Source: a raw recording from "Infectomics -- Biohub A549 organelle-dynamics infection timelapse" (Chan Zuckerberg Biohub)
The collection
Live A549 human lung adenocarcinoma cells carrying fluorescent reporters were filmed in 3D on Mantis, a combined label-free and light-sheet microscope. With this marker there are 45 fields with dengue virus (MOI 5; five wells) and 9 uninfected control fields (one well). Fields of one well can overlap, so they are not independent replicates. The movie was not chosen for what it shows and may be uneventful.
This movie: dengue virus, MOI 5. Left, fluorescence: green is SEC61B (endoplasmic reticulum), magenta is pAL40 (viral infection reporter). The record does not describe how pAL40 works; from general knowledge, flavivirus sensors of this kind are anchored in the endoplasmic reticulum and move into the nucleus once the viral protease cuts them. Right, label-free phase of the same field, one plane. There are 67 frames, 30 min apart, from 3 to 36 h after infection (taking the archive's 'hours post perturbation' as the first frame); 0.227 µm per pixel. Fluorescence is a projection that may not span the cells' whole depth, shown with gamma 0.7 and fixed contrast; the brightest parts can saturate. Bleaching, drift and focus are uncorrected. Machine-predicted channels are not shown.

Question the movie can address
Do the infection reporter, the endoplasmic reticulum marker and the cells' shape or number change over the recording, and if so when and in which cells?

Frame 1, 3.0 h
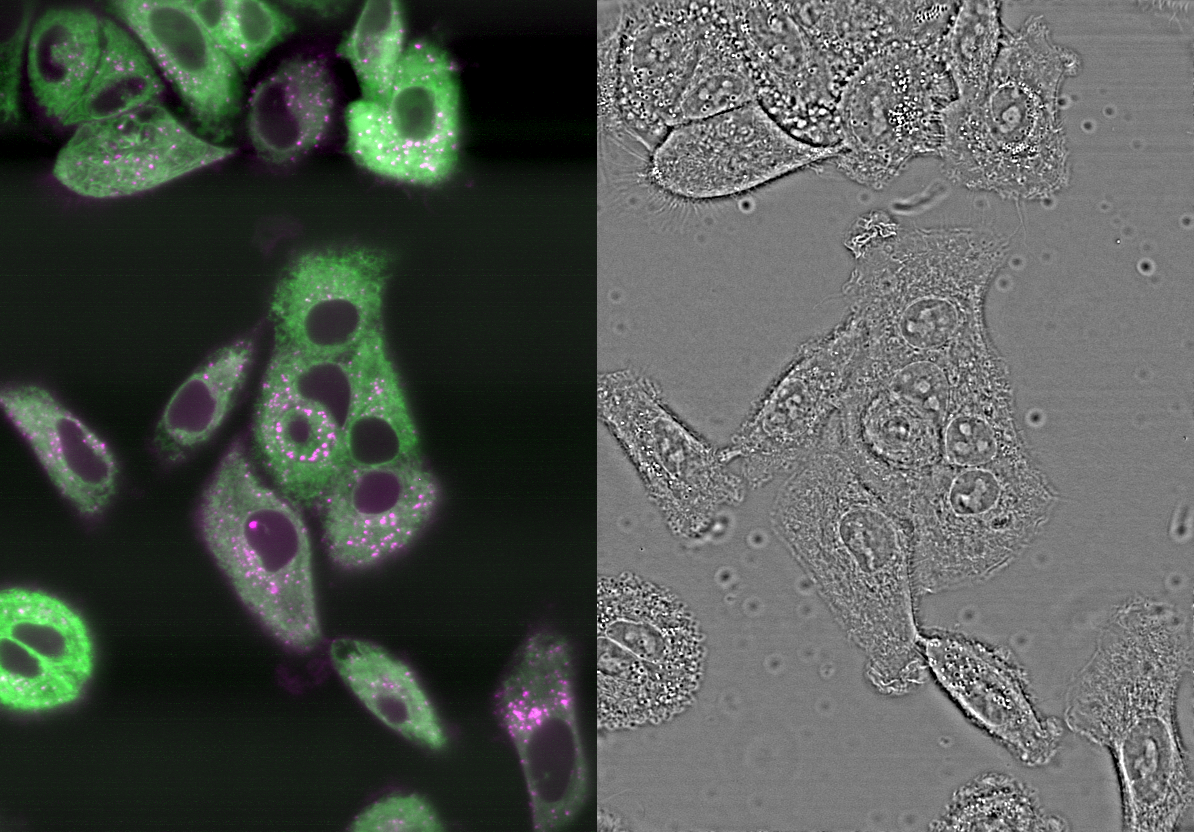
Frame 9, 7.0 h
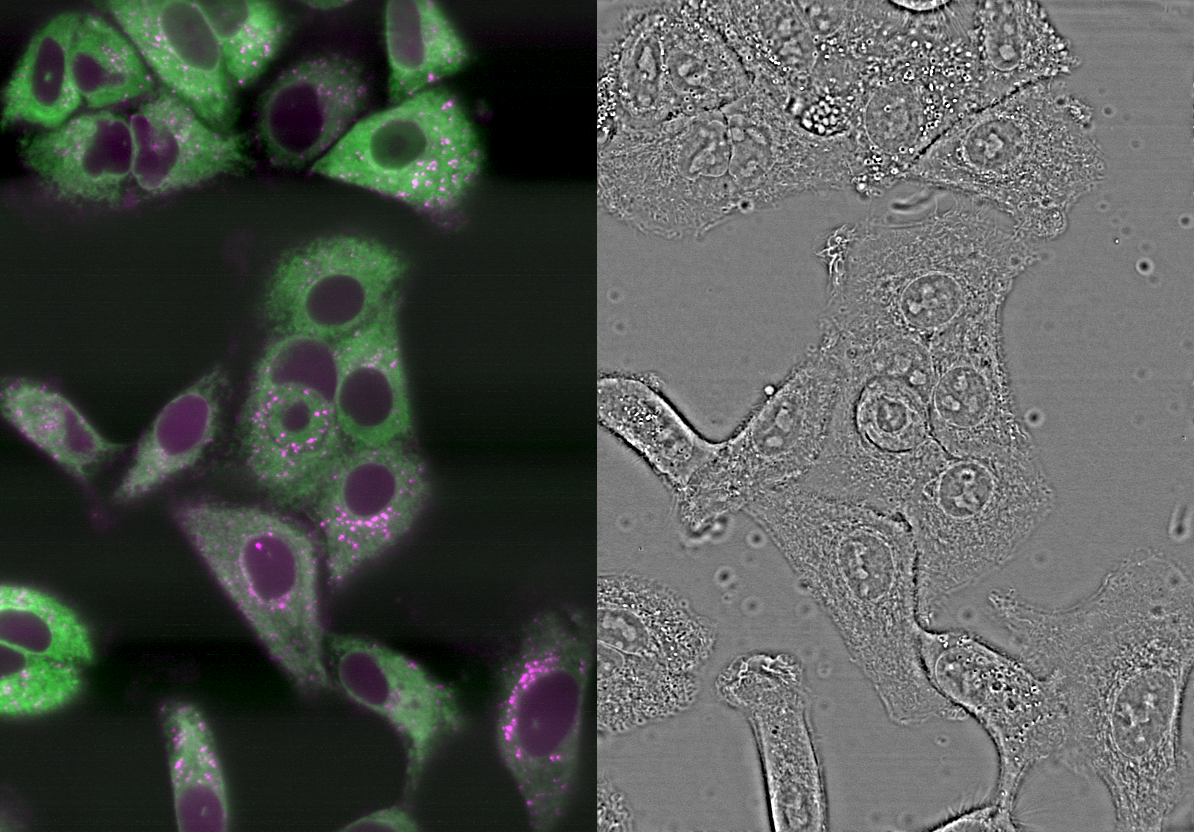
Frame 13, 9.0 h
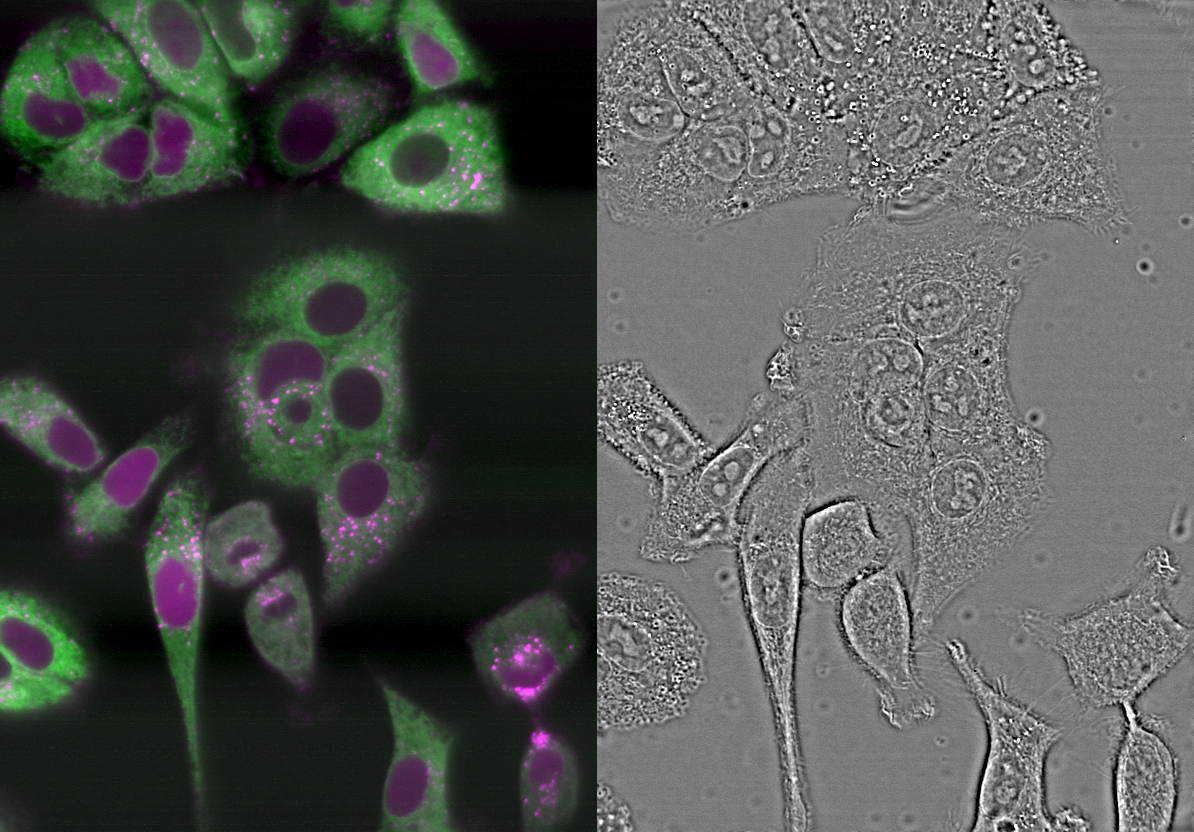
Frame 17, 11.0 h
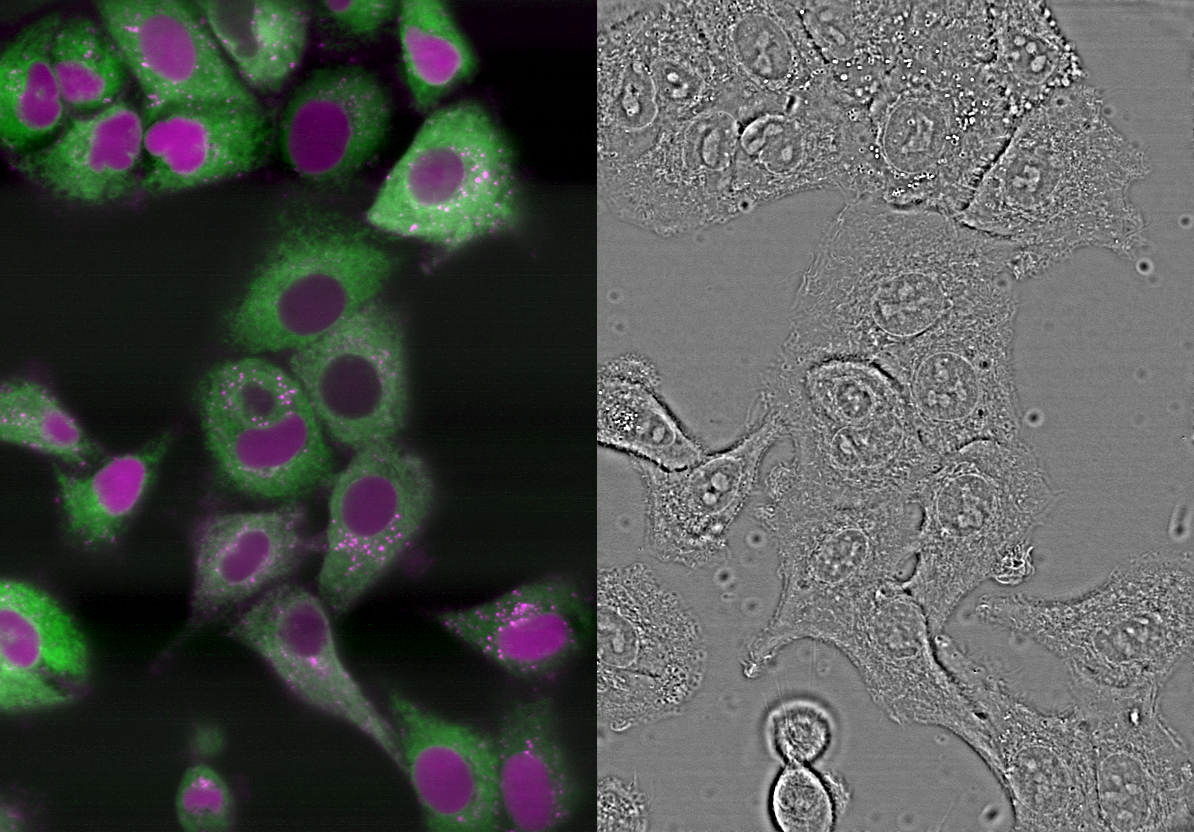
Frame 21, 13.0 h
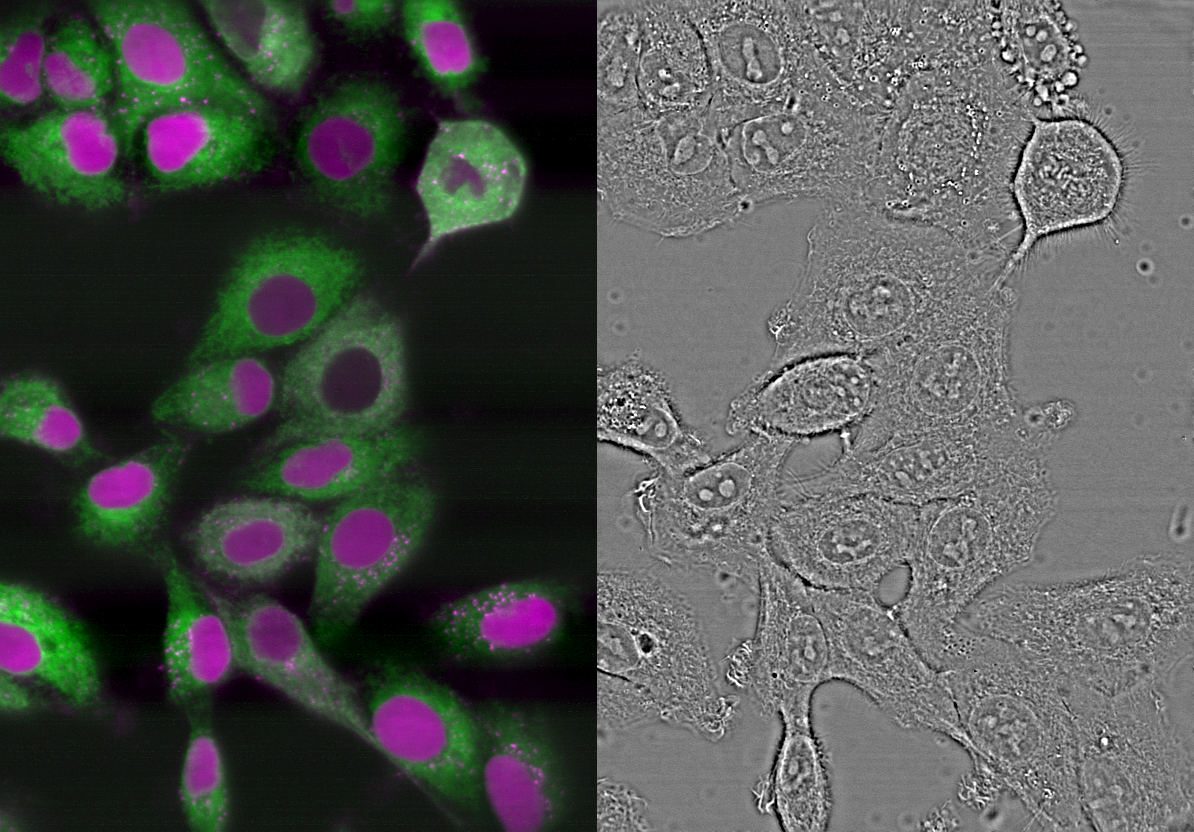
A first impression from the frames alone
An apparently engulfed cell survives its host's mitosis, and its reporter switches later than the host's. Seen: from 3 to 11 h a round cell with its own dark nucleus and ring of pAL40 puncta indents the host nucleus, which swings from above it to below it by 10.5 h. The host nucleus brightens from about 9 h while the inner nucleus stays dark. The host divides at 11.5-12 h. At 14 h a puncta-ringed dim nucleus sits beside one daughter's bright nucleus, and it approaches that brightness only by about 19 h. Known: crescent host nuclei are typical of entosis. Inference: a cell enclosed in a vacuole may be shielded from virus and infected only from its host or after release. The delay could also reflect lower reporter expression, and the cell may have lain on top rather than inside.

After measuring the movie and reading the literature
Possible cell-in-cell pair; inner reporter switches later
In one dengue-infected pair, a small round cell that looks enclosed by its neighbour is lost from view while the neighbour divides, probably reappears beside one daughter, and shows the infection signal about 4.5 to 6 hours after its host, though a nearby cell that is not enclosed is later still.

This rests on one pair in one of six movies. Whether the round cell is inside its neighbour could not be tested without the 3D stack, and the one available test of shielding went against it.

Cells sometimes enter neighbours of the same kind. The inner cell is round, the host nucleus is a crescent, and the inner cell may die, divide or leave intact. One pair in this dengue-infected A549 field fits that picture. From 3 to 11 h a small round body with its own ER ring, dark nucleus and reporter puncta presses into a host nucleus, which moves round it from above to below. Phase shows a separate outline. A projection could also make a cell lying above its neighbour look enclosed.

The host enters mitosis at 11.5 h and has two daughters by 12 h. The first reader's continuity is weaker than stated: from 11.5 to 13 h no separate inner body is visible. A dim nucleus with puncta appears at 13.5 h in the bulk of the upper daughter, where no arriving cell was seen. I infer the same cell at about 75%. It persists until the late frames, when its nuclear signal becomes patchy.

The timing difference is measured. At 11 h the host nucleus is at 247 and the inner one at 114. The later dim nucleus climbs from 103 at 14 h to 348 at 18 h and 598 at 21.5 h, passing the upper daughter's 437. The lag is 4.5 h by the nucleus-to-cytoplasm ratio passing 1, and about 6 h by half-plateau, if identity holds. The host's lower daughter reaches 593 at 19.5 h, so the inner cell does not clearly carry more reporter than the host lineage; early expression was not matched.

Being inside is not needed to explain the lag. The one neighbour followed by hand, with no sign of enclosure, had a ratio of 0.72 at 14.5 h, before its own division, when the inner cell had 1.29. Its daughters reach only about 1.0-1.1 at 16.5-17 h, against 3.03-3.78. A similar ER-anchored reporter in another cell line moves from about 8 h, with half-maximum near 14 h on average.

Five other movies, sampled at four time points, gave no second pair. The pair existed at the first frame, so the order of entry and infection is unknown.

Survival and release of engulfed cells, and cell-in-cell bodies in dividing hosts, are published. My searches found no delayed viral reporter in an inner cell. What remains new is a single timing observation, with its cause untested.

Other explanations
1. Overlying or indenting cell, never enclosed (about 0.4). For: no z-stack; small nuclear section, as an off-plane cut gives; it leaves and re-enters the imaged plane. Against: concentric ER ring and moving crescent. 
2. Shielding by a vacuole, or infection from the host or after release (about 0.12). For: inner N flat while host rises, rise follows reappearance. Against: free neighbour later; no viral stain; one pair. 
3. Lower reporter expression. Partly against: inner plateau about 600 exceeds the upper daughter's about 440, but the host's lower daughter reaches 495-513 at 16.5-17.5 h and 593 at 19.5 h, so the inner cell is not clearly a higher expresser than the host lineage. Early expression was not matched. 
4. A different cell at 13.5 h (about 0.25). For: four-frame gap, area 582 to 1069 px. Against: no arriving cell seen. 
5. Optical mixing: host signal above or below contaminates inner N. The fall from 114 (11 h) to 92 (13.5 h) fits this. It would raise, not hide, the inner signal if the added light is bright; a thin off-plane nuclear section could instead lower it. Not excluded. 
6. Physiologically slower inner cell. Not testable here.

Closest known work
Nearest: PMC7563411 (passages opened), review: crescent host nucleus; the inner cell may stay viable, divide or leave intact, and may hide from drugs, antibodies and T cells. Same shape and fate; no virus timing in the passages read. Left as new: only a later protease-reporter switch in one apparent inner cell. 
PMC9816111 (passages opened): Pals1-mutant progenitors; enclosed nuclei in dividing cells; cells engulfed, retained, released. Mouse cortex, no virus. 
PMC5505699 (passages opened): mitosis-driven entosis; mostly inner-cell death, host division can fail. Here the host made two daughters and the inner cell probably survived. 
PMC9640912 (passages opened): a similar ER-anchored protease reporter in U2OS cells with dengue; translocation from about 8 h, half-maximum about 14 h on average. Explains the switch; no cell-in-cell in the passages read. 
PMC5624876 (opened, search terms gave no match): stages of entosis in adherent cells. 
PMC10907354 (abstract only): crescent nucleus and vacuole. 
Searches for virus plus cell-in-cell returned no report of delayed infection of an inner cell.

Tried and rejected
First whole-field tracking script gave no output and left no files; replaced by per-frame segmentation with hand-chosen positions. Field-wide ranks demoted because automatic regions include gaps between cells. Candidate second pairs rejected: A4 near (330,370), two side-by-side nuclei that separate; B2 near (300,640), a dividing cell with a small ER ring; A4 lower group and main top-left group, indented nuclei without a clear second cell. Low expression is neither excluded nor needed. Saturation at most 0.8% of red pixels in sampled frames. Bleaching or display scaling cannot explain opposite trends of two adjacent nuclei in one frame; the projection can affect both the look of enclosure and the inner level.

